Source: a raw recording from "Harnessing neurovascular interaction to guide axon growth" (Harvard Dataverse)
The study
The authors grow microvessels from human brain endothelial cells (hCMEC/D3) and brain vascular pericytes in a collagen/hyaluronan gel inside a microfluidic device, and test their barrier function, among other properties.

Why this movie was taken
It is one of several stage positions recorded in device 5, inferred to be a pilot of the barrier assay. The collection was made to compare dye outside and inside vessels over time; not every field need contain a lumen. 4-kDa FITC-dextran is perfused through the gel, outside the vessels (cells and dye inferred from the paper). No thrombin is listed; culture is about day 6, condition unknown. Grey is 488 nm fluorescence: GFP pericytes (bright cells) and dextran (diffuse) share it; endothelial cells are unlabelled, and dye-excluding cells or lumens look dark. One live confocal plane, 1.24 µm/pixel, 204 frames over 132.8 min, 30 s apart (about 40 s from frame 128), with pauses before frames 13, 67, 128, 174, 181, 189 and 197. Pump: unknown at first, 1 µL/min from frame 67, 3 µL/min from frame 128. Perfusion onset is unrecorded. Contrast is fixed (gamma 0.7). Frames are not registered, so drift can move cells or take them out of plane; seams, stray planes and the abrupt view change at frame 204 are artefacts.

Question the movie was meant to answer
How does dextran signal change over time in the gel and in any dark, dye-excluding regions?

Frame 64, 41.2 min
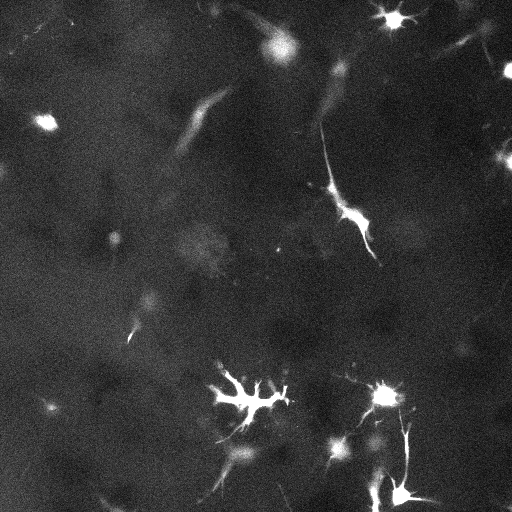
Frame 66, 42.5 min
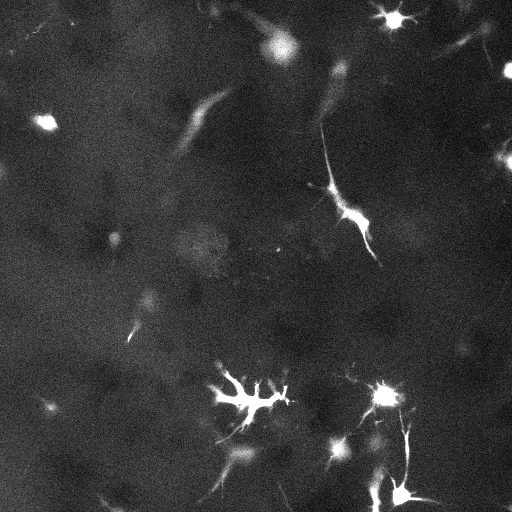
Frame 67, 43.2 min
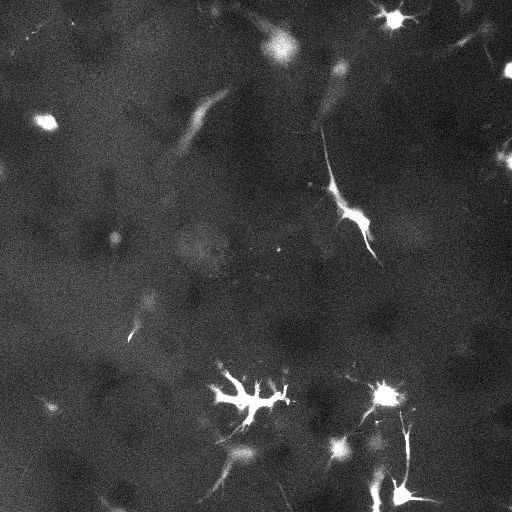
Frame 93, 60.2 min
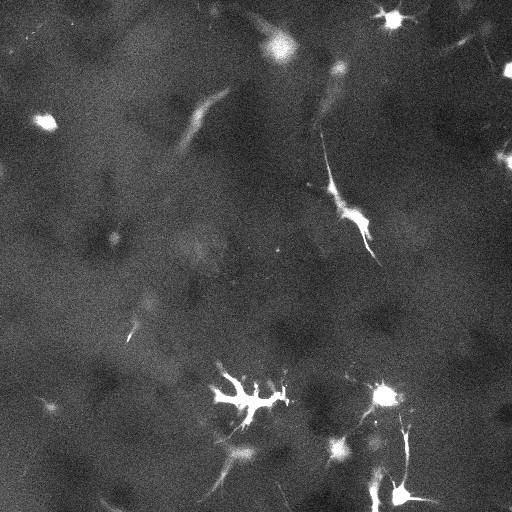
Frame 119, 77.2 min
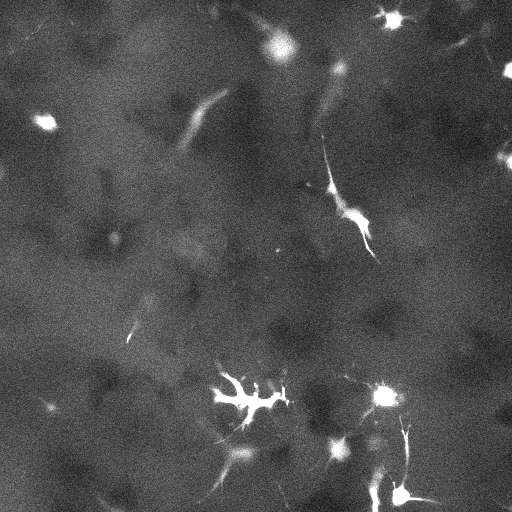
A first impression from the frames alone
Dye-poor spaces hold a fixed fraction of the gel signal even through the surge. The patches keep place and outline while the gel signal rises many-fold, and the notes measure them at about 60 to 73% of their surroundings throughout. The surge acts as an unplanned step input: a leaky compartment should lag and then catch up, and neither is visible. Established knowledge: 4-kDa dextran equilibrates over tens of micrometres of open gel in minutes. Inference: most of their signal is out-of-plane haze over solid, unlabelled endothelial clusters, or over lumens much tighter than usual for this cell line.

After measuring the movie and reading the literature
Dark patches brighten in step with the gel
Dark, dye-poor patches in the gel brighten almost in step with the dye around them, even during a sudden late rise, so they are not ordinary leaky vessels, but this movie cannot say whether they are solid cells, very tight vessels or dense gel.

Three tests would identify these patches and none can be run here: a z-stack, an endothelial label and a leaky thrombin control. Two tests that could be run went partly against the first reader: the 60-73% range holds in only 2 of 4 named regions, and 2 of 4 show a small lag that survives changes of ring.

Endothelial cells are unlabelled, so a dark patch in dextran-filled gel may be a lumen, a solid cluster or dense gel. A late jump in dye helps: a leaky lumen should lag and catch up, while stray light over a dye-free object follows at once.

What is seen: the patches stay put after drift correction and brighten with the gel. Patch A goes from 0.67 to 0.70 of its surroundings and B from 0.66 to 0.64, while the gel rises more than fivefold. The upper lobe stays near 0.56; the lower falls to 0.42, partly because pericyte light inflated its early value. In this movie 12 of 12 automatically found patches keep their ratio within 0.05 through the jump, and 8 of 12 within 0.03.

The jump looks like arriving dye: detector noise shows no gain change and fields rise at different times.

Filling within 50 min is rejected in 4 of 4 named regions and in 45 of 46 patches across three full-length movies of this device. A 12-um lumen at the paper's ~1e-7 cm/s would fill in about 50 min, so the named patches are not such lumens. In 27 of 46, no measurable filling fits best; in 16, slow filling over 200-800 min; in 3, 100 min or less. Patches were picked for being dark at the end, so any that filled are missing from this count.

What is inferred: mostly solid clusters under haze (about 65%). A very tight lumen, or a wide one with the published permeability, remains possible (about 20%), and dense matrix too (about 10%).

The other four movies agree broadly, not perfectly: 55 of 66 patches stay within 0.05, with field18 weakest at 11 of 17.

The nearest paper opened is the source itself, PMC6379421, which reports dextran mostly excluded from lumens and a permeability, but in the text read no ratio over time and no haze correction. What is new is a small internal test. A paper-like formula gives about 1e-7 cm/s in 9 of 9 patches in the first window, but other windows and normalisations do not, so this is a caution about a haze floor, not evidence against the published value.

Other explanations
1. Tight or wide lumen, about 20%. Filling time = diameter/4P. A fits best at 200-400 min and the upper lobe at 400-800 min; B and the lower lobe need no filling. As a 12-um lumen, 200-400 min is P of about 1.2-2.5e-8 cm/s, 4-8 times tighter than the paper's ~1e-7. As a lumen as wide as A looks (45-50 um), 200 min is about 1e-7, so 'much tighter than usual' is not required. Against: the paper's lumens are 12-13 um, and A's advantage over no filling is small (rms 0.013-0.015 against 0.017-0.022).
2. Dense matrix with fixed dye partition, about 10%. Same trace; cannot be tested here.
3. Ordinary leaky lumen (filling in 50 min or less), under 3% for the named patches; 1 of 46 patches elsewhere is not excluded with the middle ring.
4. Laser or gain drift made the surge, under 5%. Noise slope excludes detector gain; half-rise is 119.7 min here, 125.1 in field18, 126.8 in field06 (field09's 122.3 is truncated, so not used). Laser power was not recorded.

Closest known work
PMC6379421 (opened) is nearest: same cells and assay, 4-kDa dextran excluded from lumens. It differs in reporting permeability, not ratios through a dye step. What is left as new is only the near-constant ratio during an unplanned rise and the bound on filling time. PMC7576009 (opened, passages): brain endothelial chip using Papp = (1/dI)(dI/dt)(r/2), dextran leaking outward from a known lumen. PMC7449095 (abstract only): hCMEC/D3 form only moderately restrictive barriers, which weighs against rival 1. That out-of-plane light adds to confocal dye readings is established knowledge; no paper with this step test was found in checks.

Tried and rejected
- Processing as cause: single-plane data, no projection. Registration, ring averaging and gamma inversion could bias ratios; three ring widths, gamma 0.65-0.75 and +8 offset do not change the result. Automatic patches were chosen as dark at the end (below 0.78 of local mean), so patches that had filled by then would be missed and the clustering at 0.45-0.70 is partly selection.
- My earlier statement that the lag shrinks with other masks is withdrawn: in A and the upper lobe it survives ring width.
- Focus as cause of the lower lobe's fall: edges did not sharpen, so not shown.
- Surge lag fits in field09 and field06 are unstable (sd over 0.8), not used; on surge change, field06 dark patches dip -0.022 against -0.004 in open gel, which goes against exact proportionality there.
- Injected dips in a check start from an equilibrated lumen and are too large; checks use full history.

